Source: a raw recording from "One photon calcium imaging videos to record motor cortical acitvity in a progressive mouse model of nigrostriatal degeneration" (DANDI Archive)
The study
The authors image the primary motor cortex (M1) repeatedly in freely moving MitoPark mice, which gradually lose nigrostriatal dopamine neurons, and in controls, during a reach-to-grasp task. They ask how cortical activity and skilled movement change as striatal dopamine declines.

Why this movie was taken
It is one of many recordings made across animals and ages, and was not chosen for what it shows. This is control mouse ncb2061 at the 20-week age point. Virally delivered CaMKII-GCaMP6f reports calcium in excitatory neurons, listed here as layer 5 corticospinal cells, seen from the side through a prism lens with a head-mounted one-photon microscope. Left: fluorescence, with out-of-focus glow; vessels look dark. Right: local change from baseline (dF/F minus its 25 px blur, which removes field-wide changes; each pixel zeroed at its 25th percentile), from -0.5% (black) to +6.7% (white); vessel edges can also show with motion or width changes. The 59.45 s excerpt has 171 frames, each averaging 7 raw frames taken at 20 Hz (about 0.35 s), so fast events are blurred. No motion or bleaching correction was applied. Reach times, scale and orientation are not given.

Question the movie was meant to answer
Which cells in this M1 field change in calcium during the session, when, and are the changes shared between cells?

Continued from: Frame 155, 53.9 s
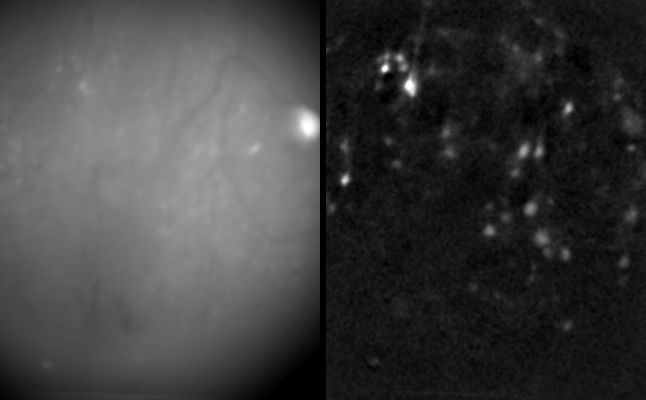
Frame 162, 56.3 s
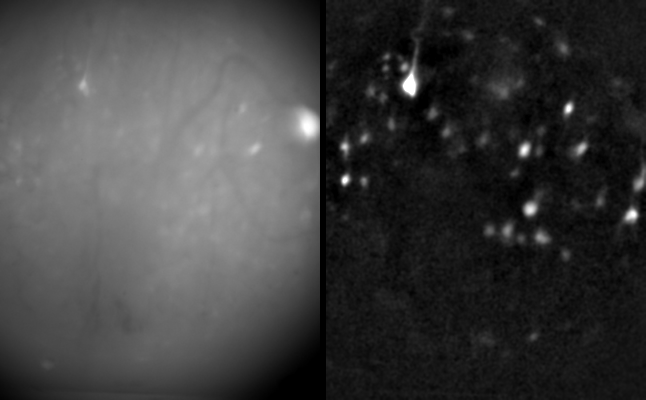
The wave becomes a sustained, selective ensemble, led by the upper-left neuron. Its soma stays at the display ceiling, its bright area spreads until about 54.9 s, and its raw fluorescence climbs from about 6% above baseline at 53.9 s to about 15% by 55.3 s, where it holds. Its apical dendrite is strongest at 54.9 s, showing in raw fluorescence, and has eased only a little by 56.3 s. Continued, probably burst-like spiking could be loading both compartments, since back-propagating spikes open dendritic calcium channels in such cells. The ring beside it peaks around 54.2–54.6 s, its lead passing to the body nearest the soma, then fades, so these bodies are probably independent sources rather than parts of that neuron.

The mid-right pair splits again: one climbs by 54.6 s and persists as its partner fades. A rounder soma below keeps building, with an oblique process from 55.3 s. At the left edge, the upper soma leads at 54.6–55.3 s before the lower regains the lead, while right-edge somata strengthen. Shared recruitment thus again yields cell-specific firing. The diffuse upper-field glow is probably out-of-focus cells or neurites, so it is weak evidence for a particular neuron.

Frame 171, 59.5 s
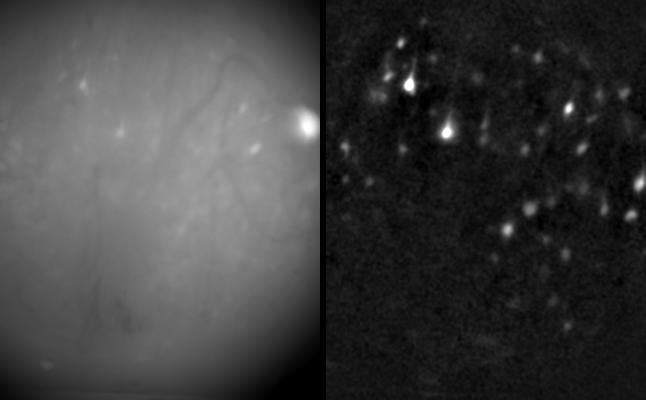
The sustained ensemble thins out, and renewed drive then selects a partly different set of neurons. The upper-left neuron stays at the display ceiling, but its bright soma area shrinks and its apical dendrite weakens, so its firing has probably slowed. The ring beside it, the left-edge cells and the prominent mid-right soma fade, mostly by 58.4 s.

A left-of-centre soma takes over in two steps: it brightens by 57.4 s, sags slightly, then climbs to the ceiling by 59.5 s with an upward process, probably its apical dendrite. It also shows in raw fluorescence, supporting real calcium entry. One member of the lower mid-right row and an upper-right soma likewise dip and recover, while their neighbours keep fading; at the right edge, the upper soma overtakes the lower.

New bodies near the upper-left neuron and faint deeper spots appear at 59.5 s as a vessel sharpens, so focus shift may contribute. Across the excerpt, shared recruitment repeatedly gives way to cell-specific firing, with no behavioural timing to explain it.

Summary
Excitatory neurons in motor cortex combine local and long-range input. When they fire, voltage-gated channels admit calcium and GCaMP6f brightens. In this control mouse, small overlapping groups take turns, without complete silence or synchrony among the visible cells. The ensemble active at 0.0 s fades over about four seconds. Broader recruitment follows near 4–5, 8–9, 15–17, 33, 38 and 54–55 s, with sparser turnover between. Members of a wave often rise within about a second, then part ways, as if shared input selects a subset whose spiking depends on each cell's own inputs and excitability. Membership is reused: about two in five sources have more than one bout, including the upper-left row, active at 16.8, 42.7 and 54.2 s. The upper-middle soma is exceptional, staying elevated from 0.0 to about 24.5 s with dips rather than silences. Activity moves deeper around 40 s. The upper-left neuron with a bright apical dendrite leads from 53.9 s, and a left-of-centre neuron joins it at 59.1–59.5 s. Movement-related drive is plausible but untested here.

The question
The movie answers it largely for which cells and when, but only partly for sharing. About 150 compact sources change, mostly in the upper and middle field, and 0.0, 10.8, 23.8, 40.2 and 59.5 s show nearly separate active sets. The number of active cells varies about twice as much as it would if each cell kept its own timing independently, so sharing is real but modest. The clearest joint onset is near 14.7 s, when about 22 cells rise within about a second; independent timing rarely gives more than 18. The other waves are not individually beyond chance, and the average pairwise correlation is near zero. Subtracting the local blur removes truly field-wide change, and the raw field itself drifts by a few per cent, so sharing may be underestimated. Lateral movement stays well below a soma's width and adds little to compact somata; overlap, clipping and depth shifts leave faint changes uncertain. Without reach times their behavioural meaning is unknown.

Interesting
1. Apical dendrites brighten with their somata, most clearly in the upper-left neuron, whose dendrite peaks at 54.9 s and fades before its soma. In visual-cortex layer 5 cells, strong joint signals could be triggered by high-frequency somatic bursts or strong tuft input, whereas low-frequency back-propagating spikes left the distal dendrite weaker (PMC6974354). A fall from bursting to slower firing could explain the fade. The coupling is fairly secure for that cell, but the mechanism is not. Faster two-photon imaging of both compartments, with dendritic inhibition, could test it.

2. The upper-middle soma is elevated for about 24 s, at or near the display ceiling from 8.0 to 19.2 s, with a low near 7 s, a dip near 14 s and a rebound at 21.7 s. Repeated spiking during a posture or holding period is possible; slow calcium clearance or high indicator load could prolong it, but the abrupt rebounds favour renewed firing. I am moderately confident in repeated spiking. Simultaneous electrophysiology and video would distinguish these.

3. Active somata span a broad range along the presumed pia-to-depth axis, although they are listed as layer 5 corticospinal cells. CaMKII labelling might include other layers or projection classes, or layer 5 might simply fill the view. Confidence is low without a scale. Retrograde spinal tracing and registered histology would identify the cells and test whether classes are recruited separately.

